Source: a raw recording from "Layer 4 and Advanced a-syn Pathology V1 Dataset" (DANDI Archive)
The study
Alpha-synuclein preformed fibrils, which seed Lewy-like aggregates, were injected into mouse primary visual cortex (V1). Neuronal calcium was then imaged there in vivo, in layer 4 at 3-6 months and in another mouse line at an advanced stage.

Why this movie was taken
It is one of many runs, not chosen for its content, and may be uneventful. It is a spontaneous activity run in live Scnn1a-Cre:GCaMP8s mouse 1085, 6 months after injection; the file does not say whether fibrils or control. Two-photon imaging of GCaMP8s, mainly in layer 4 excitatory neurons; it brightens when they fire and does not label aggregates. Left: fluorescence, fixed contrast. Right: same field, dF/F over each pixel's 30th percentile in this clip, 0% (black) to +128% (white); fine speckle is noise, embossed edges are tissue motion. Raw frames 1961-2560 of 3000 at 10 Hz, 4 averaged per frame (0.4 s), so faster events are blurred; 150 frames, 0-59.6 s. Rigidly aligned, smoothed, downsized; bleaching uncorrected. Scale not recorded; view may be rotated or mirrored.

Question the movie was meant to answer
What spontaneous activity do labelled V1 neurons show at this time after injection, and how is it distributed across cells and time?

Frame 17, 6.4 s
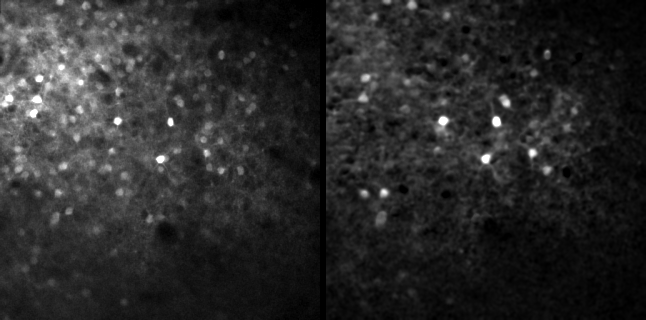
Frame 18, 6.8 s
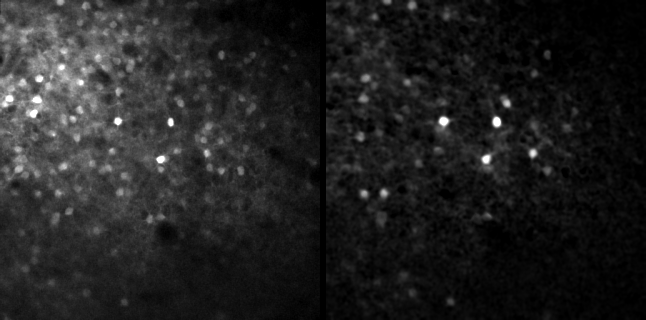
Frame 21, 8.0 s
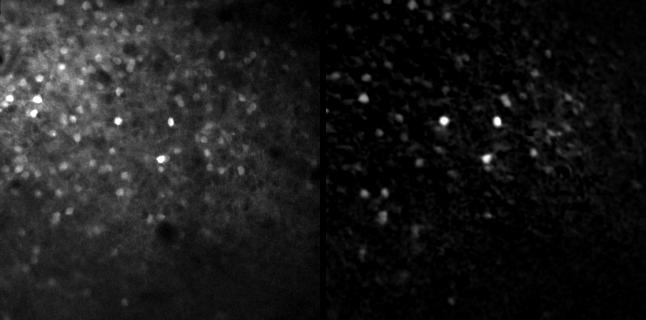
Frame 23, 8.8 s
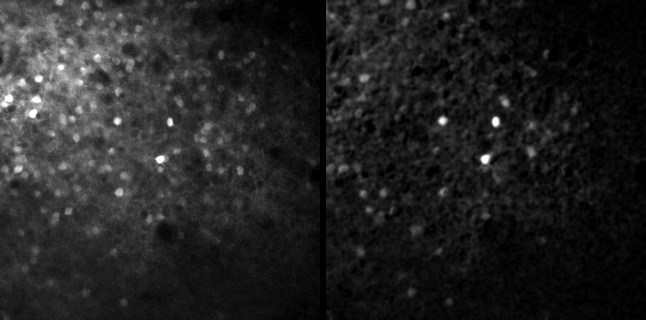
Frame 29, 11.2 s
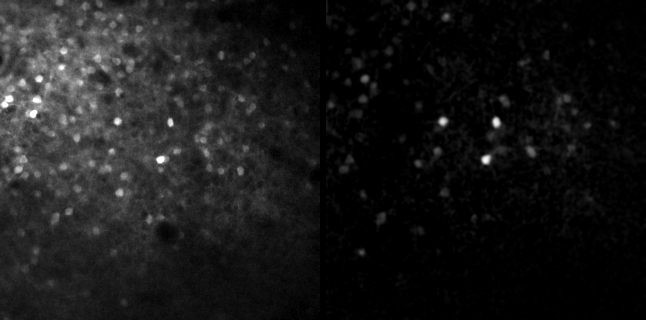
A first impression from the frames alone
The triangular neuron and its partner appear to be the same two cells in the 27-34 s episode and the final trio, with the same recruitment order. The notes treat the 28.8 s pair and the 58.8 s late joiner with its early-active neighbour as separate events. Matched across the fixed close-ups, they appear to be the same two somata. At 27.2-28.8 s the round partner is strong first, then the triangular cell nears the ceiling with a process. At 56.4-59.6 s the partner leads again, and the triangular cell joins at 58.8 s with a curved process. Both positions also look modestly raised at 6.4-6.8 and 10.0 s, and both stay raised to about 34-35.6 s. The third soma joins in the early and middle episodes but barely in the last, when a different cell takes part. A recurring pair with a repeated order and a flexible extra member would fit a local ensemble in spontaneous layer 4 activity. Common input or shared neuropil could also produce it, and two strong episodes are few.

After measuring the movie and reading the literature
Same two neurons recur, but no fixed order
Two nearby visual cortex neurons light up together in three main episodes of one 60-second clip, but their order is reversed in one of the three and some distant cells follow them about as closely, so nothing here requires a special local group.

What the claim needs but lacks: joint-event counts over the whole session and a second run of the same field. Neither is available, and neither same-mouse movie opened could be matched to this field. The order and membership tests that could be run gave no support.

What is seen: the reader matched the cells correctly. The triangular neuron (A) and round partner (B) occupy identical pixels in 3 of 3 main episodes, with the same curved process on A at frames 73 and 148. Motion is at most half a pixel and the signals survive neuropil subtraction. The third soma (C) is strong early and in the middle but nearly absent at the end, when D rises.

B precedes A in 2 of 3 episodes, by 0.5 s and 2.6 s. In the early one A precedes B by about 0.5 s; the reversal survives added noise, although its interval is wide (0.2 to 4.9 frames) and this is the episode with the broadest background brightening. A small later co-onset again has B one frame ahead, so 3 of 4 if counted. C leads both in the middle episode. A planted fixed-delay copy was recovered in all three episodes, so the test could see a fixed order; across the population, order between episodes is no more consistent than permuted order.

Co-activity is real: r about 0.7, above every circular shift. But 13-16% of active pairs pass that test, and cells 95 and 180 px away correlate with A similarly. Against this ordinary reading, A-B stays at the 92nd-95th percentile for its distance after removing the population mean, near pairs exceed far pairs in every movie, and A and B are the only cells of 138 above 80% in both later episodes (p=0.09). A local ensemble therefore remains possible, about 20%.

Could processing produce it? Averaging four raw frames (0.4 s) limits the early and middle lags to about three averaged-frame widths at best between them, so those are near the resolution limit; the final 6.4-frame lag is not. The 60 s excerpt holds only three main episodes and cuts the last one off, so recurrence cannot be judged. Neither step could create the co-activity itself (inference).

Cause and mechanism are untested. Treatment is unrecorded, so nothing follows about fibrils. Recurring ensembles with stable and flexible members are known in layer 2/3 visual cortex (PMC8376248, opened); only the layer 4-targeted setting differs. The claim covers two cells in one clip.

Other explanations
1. A specific local ensemble with A and B as core members, without fixed order (about 20%). For: high partial correlation, the only two cells above 80% in both windows, excess of near over far correlated pairs. Against: similar correlation in remote cells, C nearly absent finally, shared membership not above shifted chance, pair picked post hoc.

2. Fixed recruitment, B then A (about 3%). For: 2 of 3 main episodes, 3 of 4 with the small one. Against: reversed early; lags from -1.2 to +6.4 frames; C ahead of B in the middle; no order concordance in the population.

3. Shared neuropil, motion or display artefact (under 5% for the joint activity). Against: survives annulus subtraction at several radii; motion at most 0.5 px; half-rises precede right-panel saturation. For: broad brightening in the early episode can bias its onsets.

4. Fibril-induced synchrony: cannot tell; treatment not recorded.

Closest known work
Nearest, PMC8376248 (opened, passages): Long-term stability of cortical ensembles, eLife 2021. Same: spontaneous coactive groups in mouse visual cortex by two-photon imaging, circular-shift tests, stable core with flexible neurons. Differs: layer 2/3, many sessions over weeks, population statistics; no pair lead order in the passages read. What is left as new: only that this occurs in one layer 4-targeted clip, in two cells, not shown to be an ensemble.

PMC8643497 (opened, passages): calcium imaging after striatal fibril injection. Same: fibril-injected mice, 10 Hz, pairwise correlations against circular shifts. Differs: layer 2/3 somatosensory cortex at 9 months; correlation raised during whisking, not in stationary epochs.

PMC3689151 (not opened; abstract): repeated spike sequences in hippocampal CA3 ex vivo at millisecond precision, a far faster scale.

PMC4338011 (not opened; abstract): mouse V1 spontaneous pairwise correlations rise under anaesthesia; brain state sets such correlations.

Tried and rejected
Registering the field to two other movies of the same mouse (shifts, mirror, rotation up to 20 degrees): no match. Left-panel amplitudes: clip at the display ceiling. Within-episode cross-correlation: broad or double-peaked, too coarse alone. Population order concordance: within the permutation range in every comparison, though only 7-32 cells qualify. Shared members of the middle and final windows: not above shifted chance at any threshold, p 0.09-0.39.

